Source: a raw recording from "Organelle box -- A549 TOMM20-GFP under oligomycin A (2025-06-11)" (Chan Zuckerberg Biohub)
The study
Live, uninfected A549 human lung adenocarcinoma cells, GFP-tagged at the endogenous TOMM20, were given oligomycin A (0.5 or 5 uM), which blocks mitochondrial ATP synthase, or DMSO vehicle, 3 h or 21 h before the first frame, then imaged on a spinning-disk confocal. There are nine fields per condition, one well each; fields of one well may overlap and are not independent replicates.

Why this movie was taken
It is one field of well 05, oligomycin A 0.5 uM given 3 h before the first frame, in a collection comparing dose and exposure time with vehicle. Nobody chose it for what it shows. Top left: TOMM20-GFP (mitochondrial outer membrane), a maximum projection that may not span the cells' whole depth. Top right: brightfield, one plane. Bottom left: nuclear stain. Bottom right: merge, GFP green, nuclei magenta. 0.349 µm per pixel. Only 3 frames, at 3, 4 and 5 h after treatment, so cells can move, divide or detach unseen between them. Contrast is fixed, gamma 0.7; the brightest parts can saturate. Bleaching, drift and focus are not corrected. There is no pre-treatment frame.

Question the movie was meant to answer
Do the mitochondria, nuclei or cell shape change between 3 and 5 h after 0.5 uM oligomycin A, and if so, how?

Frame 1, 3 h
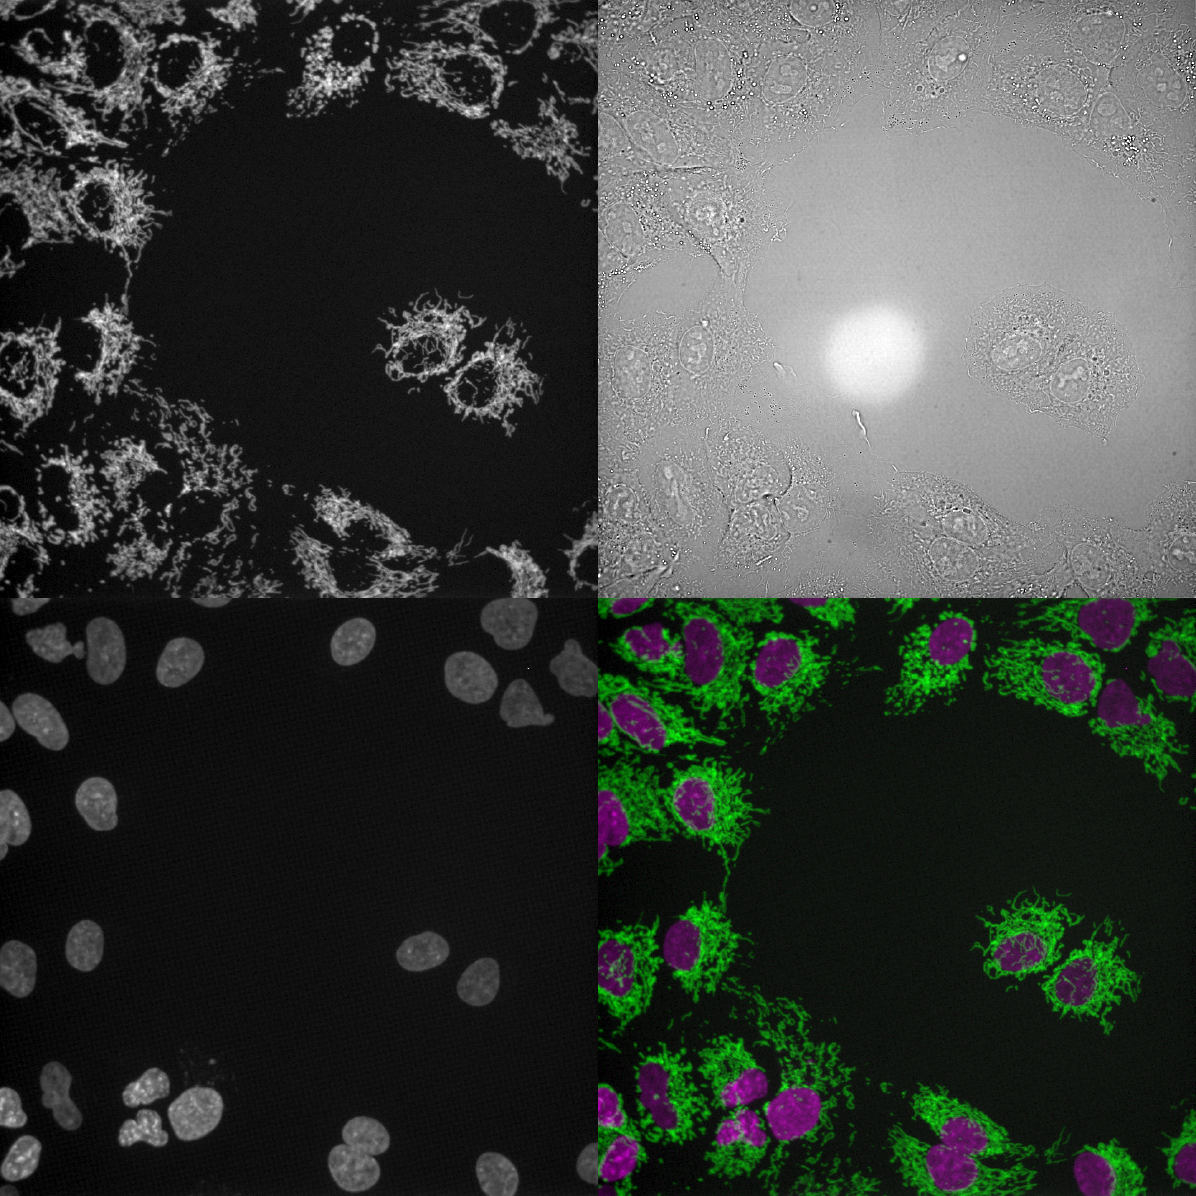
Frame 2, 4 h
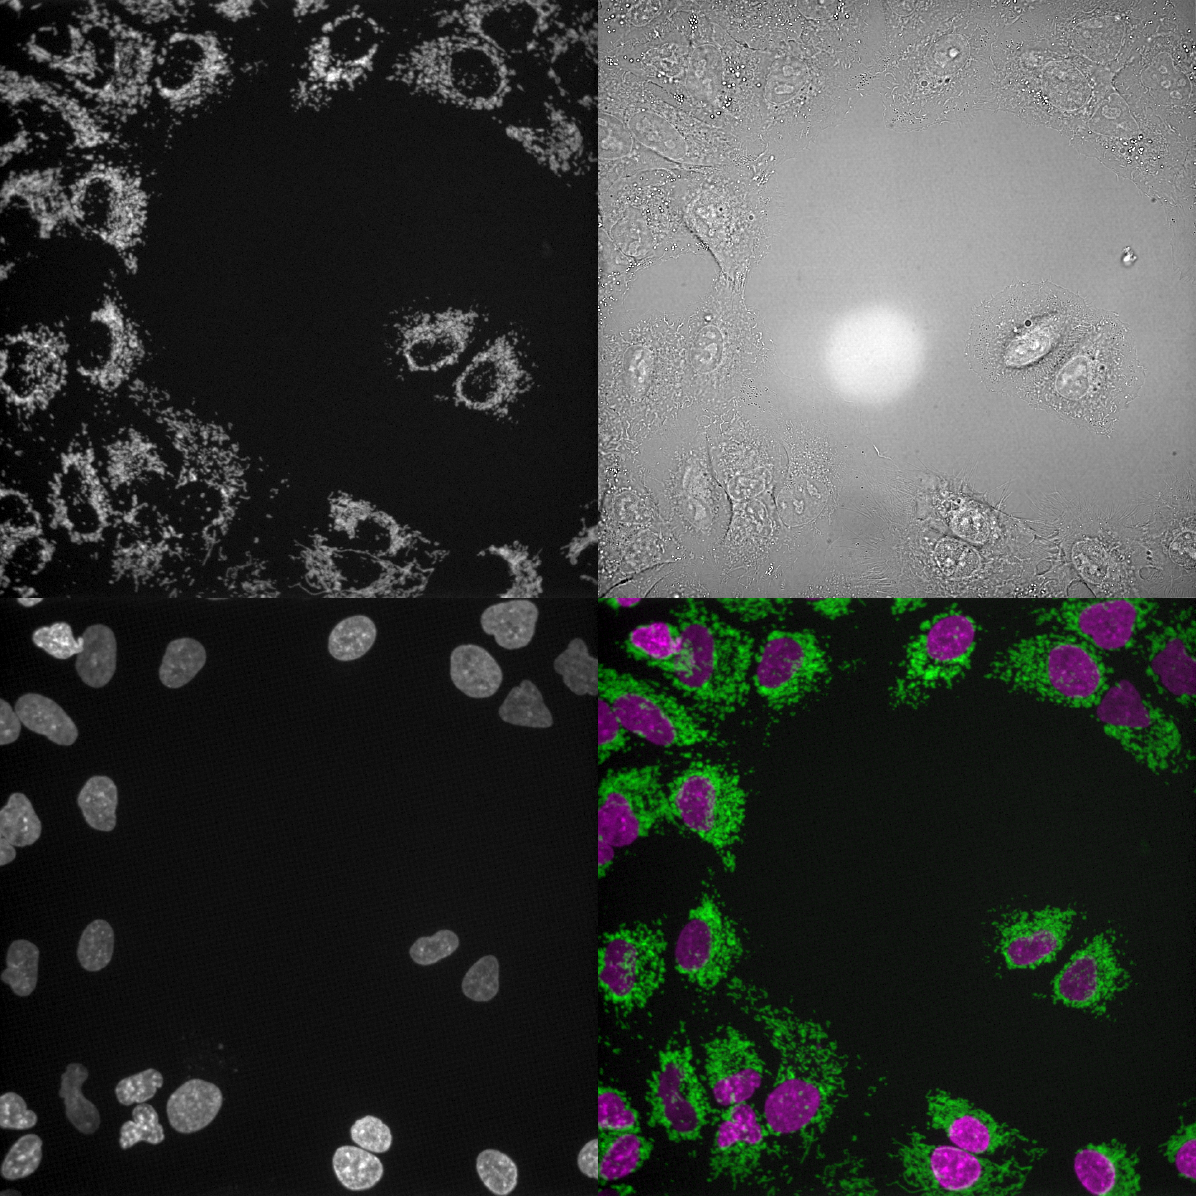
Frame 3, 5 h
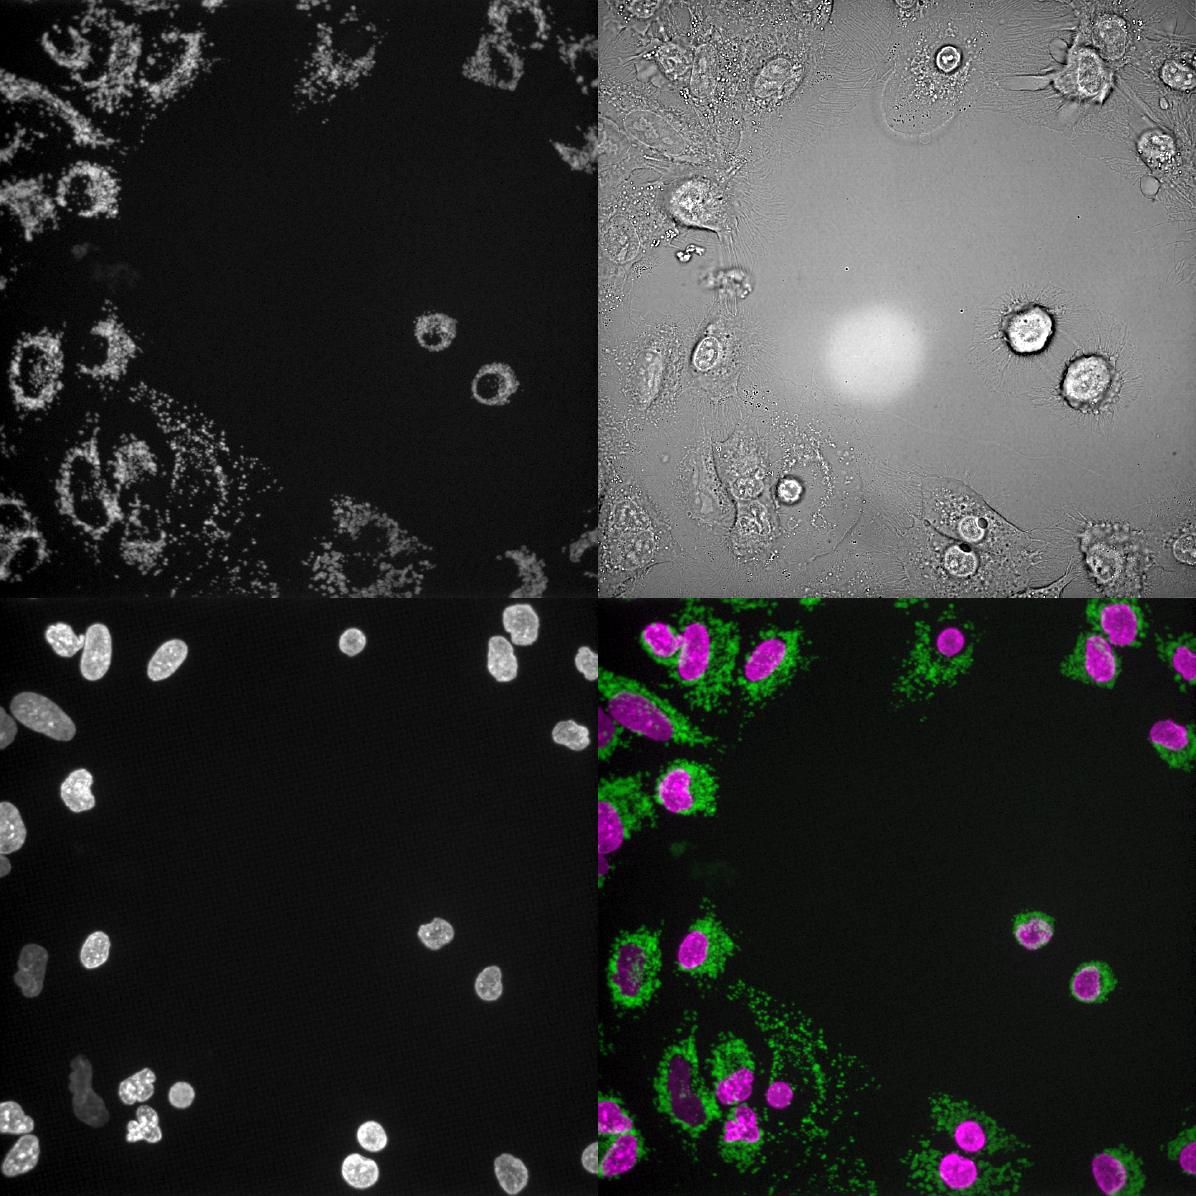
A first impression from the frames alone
Where mitochondria sit at 4 h may foretell how the cell fails at 5 h. In the isolated pair, mitochondria are already drawn in around the nucleus at 4 h while the margins are still spread; both cells contract by 5 h, with textured nuclei. In the top-centre, broad and bottom-centre cells, mitochondria stay scattered and nuclei become small, round and intensely stained inside spread cytoplasm. Inference: inward mitochondrial transport or actomyosin tension may come before contraction, whereas cells that lose ATP sooner may be unable to contract and go straight to pyknosis. The numbers are small, and an upper-right cell with fairly spread mitochondria at 4 h also contracts.

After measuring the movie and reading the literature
Compact mitochondria loosely mark cells that later contract
In one drug-treated well, 23 of 59 cells contracted by 5 h, and these tended to have mitochondria nearer the nucleus an hour earlier than cells that failed in another way or stayed spread, but much of the difference was already there at the first frame and both kinds of failure also occur without the drug.

What cannot be tested comes first. The proposed causes, inward transport, tension and early ATP loss, need a myosin test, an ATP sensor and frames minutes apart; these movies have none. The contrast between contracting and pyknotic cells is also not replicated: five of seven pyknotic-like cells lie in the field where the idea arose, and the other three fields supply two (p 0.23).

The described cells are real. In the isolated pair, mean mitochondrial distance from the nuclear edge falls from about 5.3 to 4.0 um before both cells round up; the four cells named as pyknotic stay at 5.1-10.3 um. Two upper-right cells contract with almost no inward movement, and one bottom-centre cell draws in but goes pyknotic.

Across 59 cells of four fields of one well, 23 contracted, 7 became pyknotic-like and 29 stayed spread. Contracted cells had more compact mitochondria at 4 h than pyknotic-like (AUC 0.88) or spread cells (0.75), and the second difference holds without the discovery field (0.83). But much of it exists at 3 h (0.83 and 0.67), and positions correlate between frames at 0.91. Inward movement over 20 percent occurred in 5 of 22 contracted cells, none of 7 pyknotic-like and 4 of 28 spread ones. Among cells not yet thickened at 4 h, the position does not predict contraction, and machine measures of fate show no correlation. A thickening cell also looks more compact in a maximum projection, so part of the 4 h signal may be contraction already begun.

The vehicle field weakens a role for drug-induced ATP loss. Mitochondria draw in by the same median amount, 7 of 32 cells contract and one becomes pyknotic-like with compact mitochondria. Inward change there does accompany contraction (0.77, p 0.03), which favours movement as part of contraction, with or without oligomycin. Failure was more common with drug, 30 of 59 against 8 of 32, but with one well each this does not settle the drug's share.

Imaging light is my inferred common stress, not a finding. In the area imaged twice, four of four cells contracted against two of fourteen outside; counting either failure, it is four of four against seven of fourteen (p 0.12). There is no unlit control.

Perinuclear clustering before rounding death is reported for another insult (PMC8835529). What remains new is a small, unreplicated hint that lasting mitochondrial spread, or simply cell flatness, goes with the manner of failure. Unlit neighbours and replicate wells should come first.

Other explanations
Shares below add with the 50 percent above to 100.
1. Inward movement of mitochondria, by transport or tension, is an early part of contraction (20 percent). For: pair ratios 0.72-0.77; change R<S 0.68 (p 0.05) in drug and 0.77 (p 0.03) in DMSO. Against: change does not separate R from P (0.62, p 0.44); only 5 of 22 contracted cells drew in by over 20 percent, against 4 of 28 survivors; no prediction among cells not yet thickened. Needs frames every few minutes and myosin inhibition; not possible here.
2. P and R are stages of one path, or differ only in adhesion (20 percent). For: hourly frames cannot order them; P cells tend to be the most spread at 3 h. Against: no cell was seen to pass from one to the other.
3. Earlier ATP loss stops contraction (5 percent). For: contraction needs ATP (established). Against: same end states in vehicle; the vehicle P cell is compact; in glioma cells glycolytic activity sustains ATP under oligomycin (PMC6255871). Needs an ATP sensor; not possible here.
4. Projection or scoring makes the association (5 percent). For: a thickening cell stacks mitochondria over the nucleus and looks more compact in a maximum projection; machine fate measures do not correlate. Against: a centre-based measure that includes pixels over the nucleus gives R<P 0.81 and R<S 0.70.

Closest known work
Nearest, passages opened: PMC8835529, plasma-activated medium causes mitochondrial fragmentation and perinuclear clustering before loss of membrane integrity, with round blebbed cells and shrunken nuclei. Same: mitochondria near the nucleus go with rounding death. Differs: oxidative insult, one-sided clustering, other cancer cells, no comparison of two fates. Left as new: only the suggestion that standing mitochondrial spread separates contraction from pyknosis, on 7 P cells. 
PMC11468280 (passages opened): Hoechst live imaging; authors cannot exclude phototoxicity with high-resolution objectives; different cells, 4x, no mitochondria. 
PMC8718804 (passages opened): blue light changes PC3 motility; no mitochondrial position. 
PMC11567556 (passages opened): light dose alters mitochondrial and death genes in organoids. 
PMC6255871 (passages opened): ATP under oligomycin in glioma cells. 
PMC9001718 (not opened, abstract only): NAD metabolism and apoptosis against necrosis; not mitochondrial position. 
PMC2778554 (not opened, abstract only): DMPK isoform, perinuclear clustering and apoptosis.

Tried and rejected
Distance normalised to cell extent: brightfield mask merged neighbours, unusable. Nuclear area change 3->4 h: no prediction. Brightfield contrast round the nucleus at 4 h: higher in R than S (AUC 0.72 drug, 0.79 DMSO) but no R vs P separation (0.50). Mitochondrial area at 4 h: R<P 0.81 p 0.04, R<S 0.66 p 0.08, same sense as a size effect. Ambiguous fates dropped: R<P 0.95, R<S 0.73 for 4 h distance; 3 h gives 0.95 and 0.64 (p 0.22). Machine fate measures: no correlation. Light-overlap test with either failure counted: p 0.12. Dropped from the first draft: a survivor said to draw in most (0.66), because its nucleus was wrongly split. Excluded: GFP-negative cells, one mitotic cell in each of 001001 and DMSO, cells already round at 3 h, duplicates. One observer scored fate once after seeing the movies, so not strictly blind. The movie limit was spent: 21 h wells and second vehicle field not opened.

